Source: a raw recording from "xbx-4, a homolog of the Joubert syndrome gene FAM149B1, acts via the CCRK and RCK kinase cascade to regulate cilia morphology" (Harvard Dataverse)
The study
The authors study XBX-4, the worm homolog of the Joubert syndrome protein FAM149B1, in sensory cilia. They filmed GFP-tagged XBX-4 in live wild-type and dyf-18 mutant worms (DYF-18 is the worm CCRK kinase), in AWA, amphid and phasmid cilia, to make kymographs and measure particle velocities. All recordings were deposited, including those filed as not moving or discarded, so movement should not be assumed.

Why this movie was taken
It is one of several AWA recordings in the dyf-18 mutant, alongside wild-type ones. It shows a live head at the cilia of the AWA olfactory neuron. Grey is XBX-4::GFP, from a gpa-4-derived AWA promoter (promoter and tag order inferred from the file name); dendrites and autofluorescence may also appear. Single plane, one channel (488 nm), 512 x 512 px, 0.133 µm per pixel; 157 frames, 0.301 s apart, 0 to 46.9 s. No stimulus is recorded; age, immobilisation and orientation are unknown. Smoothed, fixed contrast with gamma 0.5 (bright spots may clip), no bleach correction. Probably motion-aligned by the authors: shifting black edges, jumps or rotations can be artefacts.

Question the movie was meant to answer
How is XBX-4::GFP distributed in AWA cilia of a dyf-18 mutant, and do any particles move along them and, if so, how fast?

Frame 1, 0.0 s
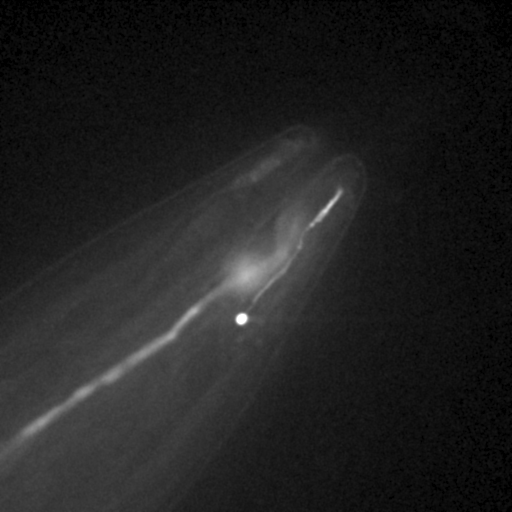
The system is the sensory ending of AWA, a neuron that detects odours at the nose. Its dendrite runs to the head tip and ends in a cilium built and maintained by intraflagellar transport (IFT), in which kinesins carry cargo outward and dynein returns it. In wild-type adults, AWA cilia branch into an arbor. DYF-18/CCRK, acting with the MAK kinase DYF-5, normally restrains axonemal microtubule stability and cilium length; without it worm cilia elongate (PMC9391949), and AWA cilia branch less. The test here is where XBX-4 settles without DYF-18, and whether it travels like IFT cargo or stays put.

At this moment XBX-4::GFP fills the dendrite and reaches a hazy swelling, probably the out-of-focus dendritic ending, with a blurred extension that may be part of its cilium. A sharply focused thin process, probably a cilium, runs for about 20 µm back from the nose without obvious branches, consistent with the mutant form. XBX-4 is faint and slightly beaded along most of it but concentrated in the 6 µm or so nearest the nose. That end may be the tip, or, since other dyf-18 AWA cilia loop at the nose and turn back, it may be a bend with the true tip behind. The saturated spot near the rear end could then be base, tip or an unrelated granule. One frame cannot reveal transport.

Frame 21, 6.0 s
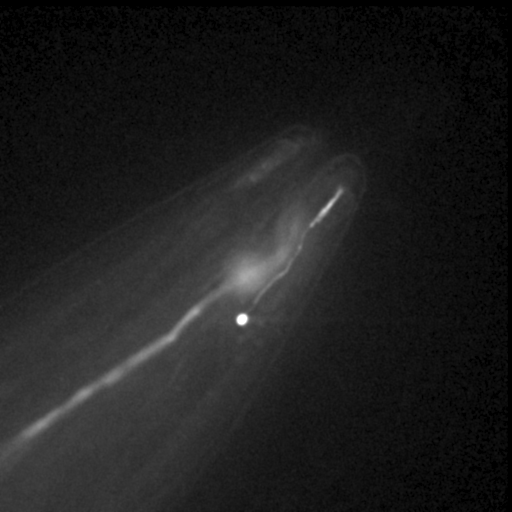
XBX-4 does two things over these six seconds: most of it holds its place, while a little of it travels. The 6 µm or so nearest the nose stays enriched, with the same abrupt rear edge. A freely diffusing protein would tend to spread out of so short a region within seconds, so this pool is probably retained, perhaps on the axoneme or by a balance of delivery and removal. Bundled or better-focused membrane could still exaggerate the contrast.

Along the faint stretch behind it, weak particles run away from the nose, leaving the pool's edge near 0.3, 2.4 and 4.5 s and moving at roughly 1.7 to 2.2 µm/s. Steady, directed movement over several micrometres means a motor, not diffusion, so XBX-4 probably rides IFT trains. Which motor depends on where the tip lies: dynein if the nose end is the tip, a kinesin if the cilium has turned back there. The speed resembles the 1.7 µm/s of dynein-driven trains in other worm cilia (PMC5331336), but does not settle it. The dendritic swellings stay put, suggesting thickenings or stationary pools. The slight dimming is shared by surrounding tissue and is probably bleaching or focus, not loss of protein.

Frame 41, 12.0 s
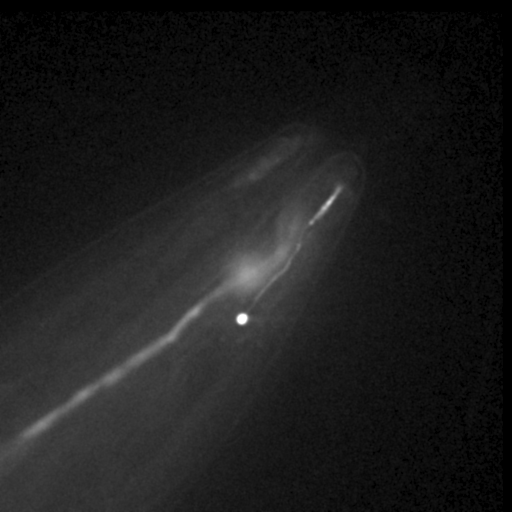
XBX-4 keeps the same overall distribution for another six seconds, which strengthens the case that the nose-end pool is sustained rather than a passing wave. Its rear edge stays abrupt, and the small bead partway along the thin process stays put, so that bead is probably anchored protein or a local varicosity. Traffic continues past it but is weaker: one faint particle leaves the pool near 10 s and moves away from the nose at about 2 µm/s. The pool can therefore be stable in outline while losing, and presumably regaining, molecules.

The in-focus dendrite leads into the hazy swelling, not visibly into the thin process, which fades just short of the saturated spot. The process may belong to the other AWA of the left-right pair, with its dendrite out of plane. Alternatively it may be the returning limb of a cilium that leaves the swelling through the blurred extension and turns at the nose. Calling the saturated spot a ciliary base therefore remains a guess.

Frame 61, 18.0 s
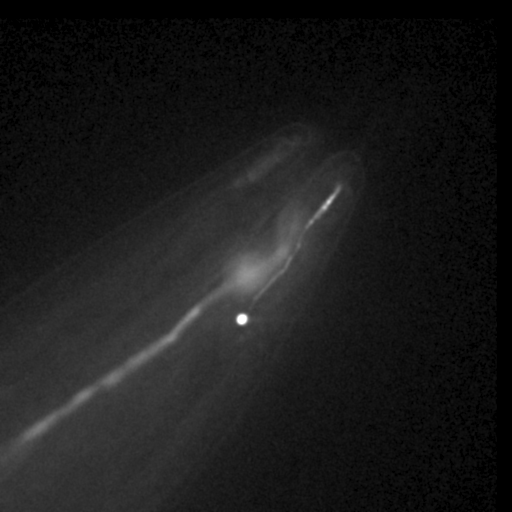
A bright XBX-4 particle is leaving the nose-end pool. It separates from the rear edge at about 17.8 s and by 18 s lies just behind it, joining the pool to the process and making a boundary that was abrupt look soft and beaded. XBX-4 is thus loaded on something that moves, most likely an IFT train, and this one carries far more of it than the faint particles so far; one of those left near 15.7 s at about 2 µm/s, also away from the nose.

The pool itself still occupies the same 6 µm or so, and losing this particle does not visibly shrink it, so the store is large compared with one load. Its edge is better seen as a place that trains cross than as a sealed compartment wall. The dendritic swellings keep their positions through 18 s, supporting stationary pools or varicosities there rather than moving carriers.

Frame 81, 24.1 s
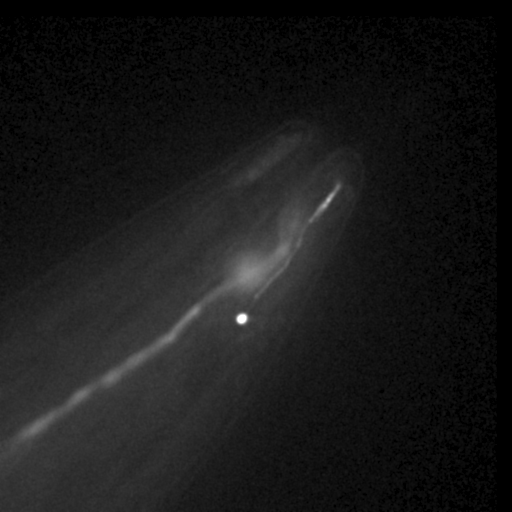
The bright XBX-4 particle runs down the thin process, away from the nose. It covers about 6 µm between 17.8 and 21.1 s at 1.9 µm/s, passing through the stationary mid-process bead near 19.6 s, which brightens as it passes and then regains its former look. It goes slightly faster later, about 2.1 against 1.8 µm/s, and then becomes too faint to follow surely. A straight run at this speed is motor-driven. Dynein-driven worm trains move at a fairly constant 1.7 µm/s (PMC5331336), while kinesin-driven trains speed up as fast OSM-3 replaces slow kinesin-II (PMC11043347). The speed alone fits return from a tip at the nose; the mild acceleration fits outward travel in a cilium that has turned back. The movie cannot decide between them.

Behind the particle the pool ends abruptly again, in its old place, and another faint run leaves it near 23.8 s at about 2 µm/s.

The worm probably made a small movement at 20.2 s: the saturated spot stretched in a single frame, roughly parallel to the process. One such jerk cannot account for progress seen across more than ten frames.

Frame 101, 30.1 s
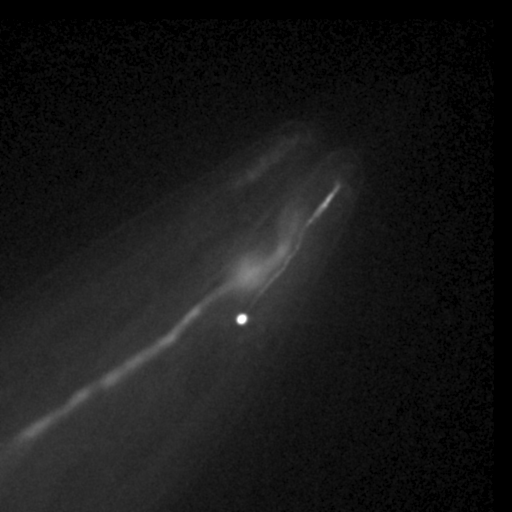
XBX-4 keeps the same layout through 30 s, concentrated in the 6 µm or so nearest the nose and sparse behind, while weak traffic continues. The particle that left near 23.8 s moves on along the process, and another leaves near 26.5 s at about 2.2 µm/s, again away from the nose. Repeated departures without a shift of the pool favour a store that is refilled, or so large that single trains barely drain it.

The pool now tapers into the fainter stretch instead of stopping sharply. A faint streak begins just behind the edge at this moment, so another departing particle probably contributes, though it is too weak to separate from a small focus change.

The rear end of the process fades as a faint line toward the saturated spot. No particle can be followed onto the spot, so a link between them is plausible but not shown. The dendritic swellings stay put.

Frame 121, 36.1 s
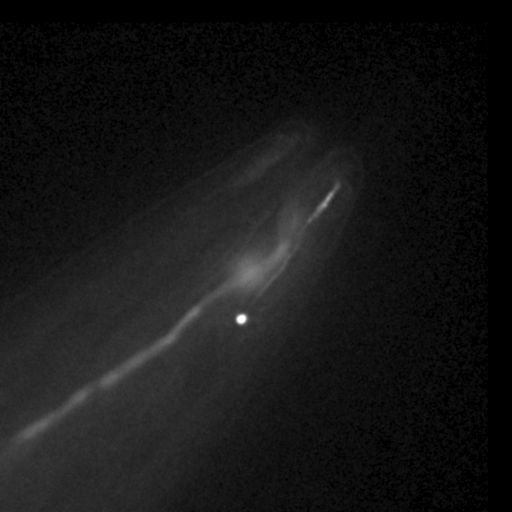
XBX-4 does not visibly redistribute between 30 and 36 s, though some of it is still moving. The pool fills the same 6 µm or so nearest the nose. One weak particle leaves it near 31.5 s and travels away from the nose at roughly 1.6 to 2.1 µm/s. A very faint streak between about 33 and 35 s slopes the other way, toward the nose, at nearly 3 µm/s; it is close to the limit of detection and is only a candidate for opposite traffic. Individual trains cannot be followed inside the pool, where their signal is lost against the stored protein.

The rear end of the process again fades short of the saturated spot, which gives no further support for that spot belonging to the cilium.

The dendritic swellings keep their positions and spacing, as expected for varicosities or stationary pools. The dendrite, process and surrounding tissue have all dimmed together, mostly through bleaching, so faint trains are now harder to see and a lower count need not mean less transport.

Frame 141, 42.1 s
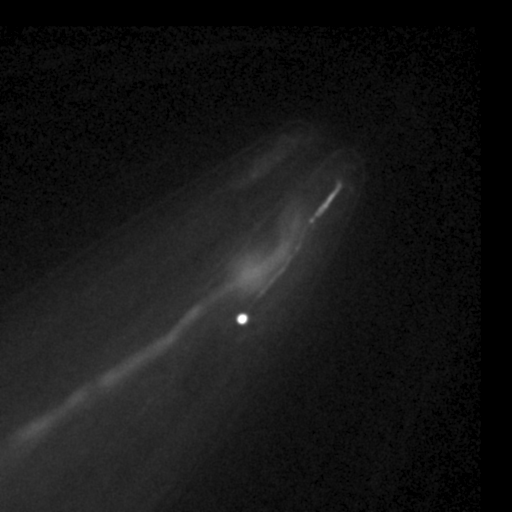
XBX-4 stays concentrated in the 6 µm or so nearest the nose, and 42 s without a lasting change favours a sustained pool over a passing wave of cargo. Transport along the fainter stretch is still running: one weak particle leaves the pool near 37.6 s and moves away from the nose at about 2.1 µm/s, the same direction and speed as earlier runs.

The pool looks beaded until about 41 s, then more even along its length, with a sharp rear edge and a small bead just at that edge. The edge lies where it did before, and the bead has been there since the start, so it is better read as stored XBX-4 coming into better focus than as an arriving train.

Between 41.2 and 41.8 s the dendrite and hazy swelling blur abruptly while the pool brightens and stays crisp. That points to a slight tilt or focus shift, not to XBX-4 moving from dendrite to cilium. The dendritic swellings keep their places.

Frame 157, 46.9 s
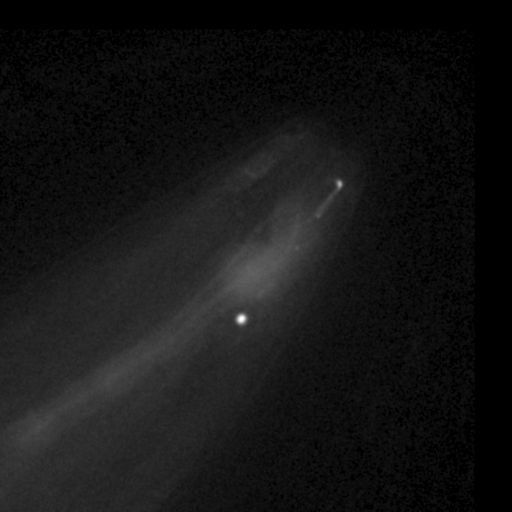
The worm's head tilts or drifts through the focal plane in these last five seconds. The dendrite and hazy swelling blur progressively and the rear part of the thin process fades out, most strongly after 44.5 s. This is too broad and too coordinated to be XBX-4 leaving the dendrite, and it hides any further runs along the process.

The same shift exposes a compact, slightly hooked XBX-4 spot at the nose end. It starts to brighten at about 42 s, rises fastest between 44 and 45.5 s and persists, while the shaft behind it dims. No particle is seen travelling into it, so it is probably signal previously out of plane: either a tip accumulation, or a bend where the cilium turns and is now seen partly end-on.

A tip store would fit impaired return; in mammalian cells, loss of CCRK makes IFT proteins overaccumulate at ciliary tips (PMC8500422). A bend would fit the looped cilia of other dyf-18 worms. The small bead midway along the process stays put, consistent with anchored protein.

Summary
AWA detects odours through a cilium at the end of its dendrite, where IFT delivers and removes proteins; DYF-18/CCRK normally restrains axoneme stability and length. In this mutant, XBX-4::GFP fills the dendrite and a hazy swelling, probably the dendritic ending. It also marks a thin, apparently unbranched process about 20 µm long, probably a cilium, whose 6 µm or so nearest the nose is enriched.

From 0 to 42 s this pool persisted in place while particles left its rear edge and ran away from the nose. The brightest left at 17.8 s and covered about 6 µm by 21.1 s at 1.9 µm/s. It briefly softened the pool's edge, which then sharpened again. The dendritic swellings and a small mid-process bead stayed in place. Gradual dimming, shared by the tissue, is mostly bleaching.

Focus stepped at about 41.5 s and drifted strongly after 44.5 s: the dendrite blurred, the rear of the process faded, and a compact spot appeared in place at the nose end.

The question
Largely answered for this cilium. XBX-4 is present in the dendrite and concentrated in the part of the process nearest the nose, sparse behind. The process is only probably an AWA cilium, because its base is not resolved and the saturated spot near its rear end remains unidentified.

XBX-4 does move. Besides the bright run, about nine weaker ones leave the pool (near 0.3, 2.4, 4.5, 10.2, 15.7, 23.8, 26.5, 31.5 and 37.6 s), at roughly 1.6 to 2.2 µm/s, all away from the nose. Traffic toward the nose is at most a faint candidate at 33 to 35 s; bright runs that way would have been seen, faint ones could be missed. Movement seems slower near the nose, about 1.5 µm/s just behind the pool against 2 µm/s farther back. Whether this is retrograde from a tip at the nose or anterograde in a cilium folded back there is unresolved. Wild-type recordings from the same set show branched arbors carrying XBX-4, so the unbranched shape fits the mutant, but one animal cannot assign the pool or the speeds to loss of DYF-18.

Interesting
1. The spot at the nose end looks slightly hooked. It may be trapped XBX-4 at a tip, or a bend in an overgrown cilium. In another dyf-18 recording XBX-4 runs toward the nose at about 0.7 µm/s in one limb of a looped process and away from it, speeding up, in the other, which favours the bend. Confidence is high that the spot is real, low to moderate on its cause. Test with z-stacks, a ciliary-base marker and an IFT marker.

2. XBX-4 falls abruptly about 6 µm from the nose end, and behind that edge the runs become visible and fast. This could mark a change in axoneme structure or of motor, several bundled branches, or better focus. Confidence is moderate for the enrichment, low for a structural boundary. Test with electron microscopy, labelled kinesins and dynein, and photobleaching of the pool.

3. The dendrite has stationary swellings, and a narrow, dim gap between two of them looks clearer at 36.1 s than at 0.0 s. They could be varicosities, organelle-rich sites or early stress beading; focus could explain the change. Confidence is low. Test with cytosolic and membrane markers, at reduced illumination, in wild type and mutant.

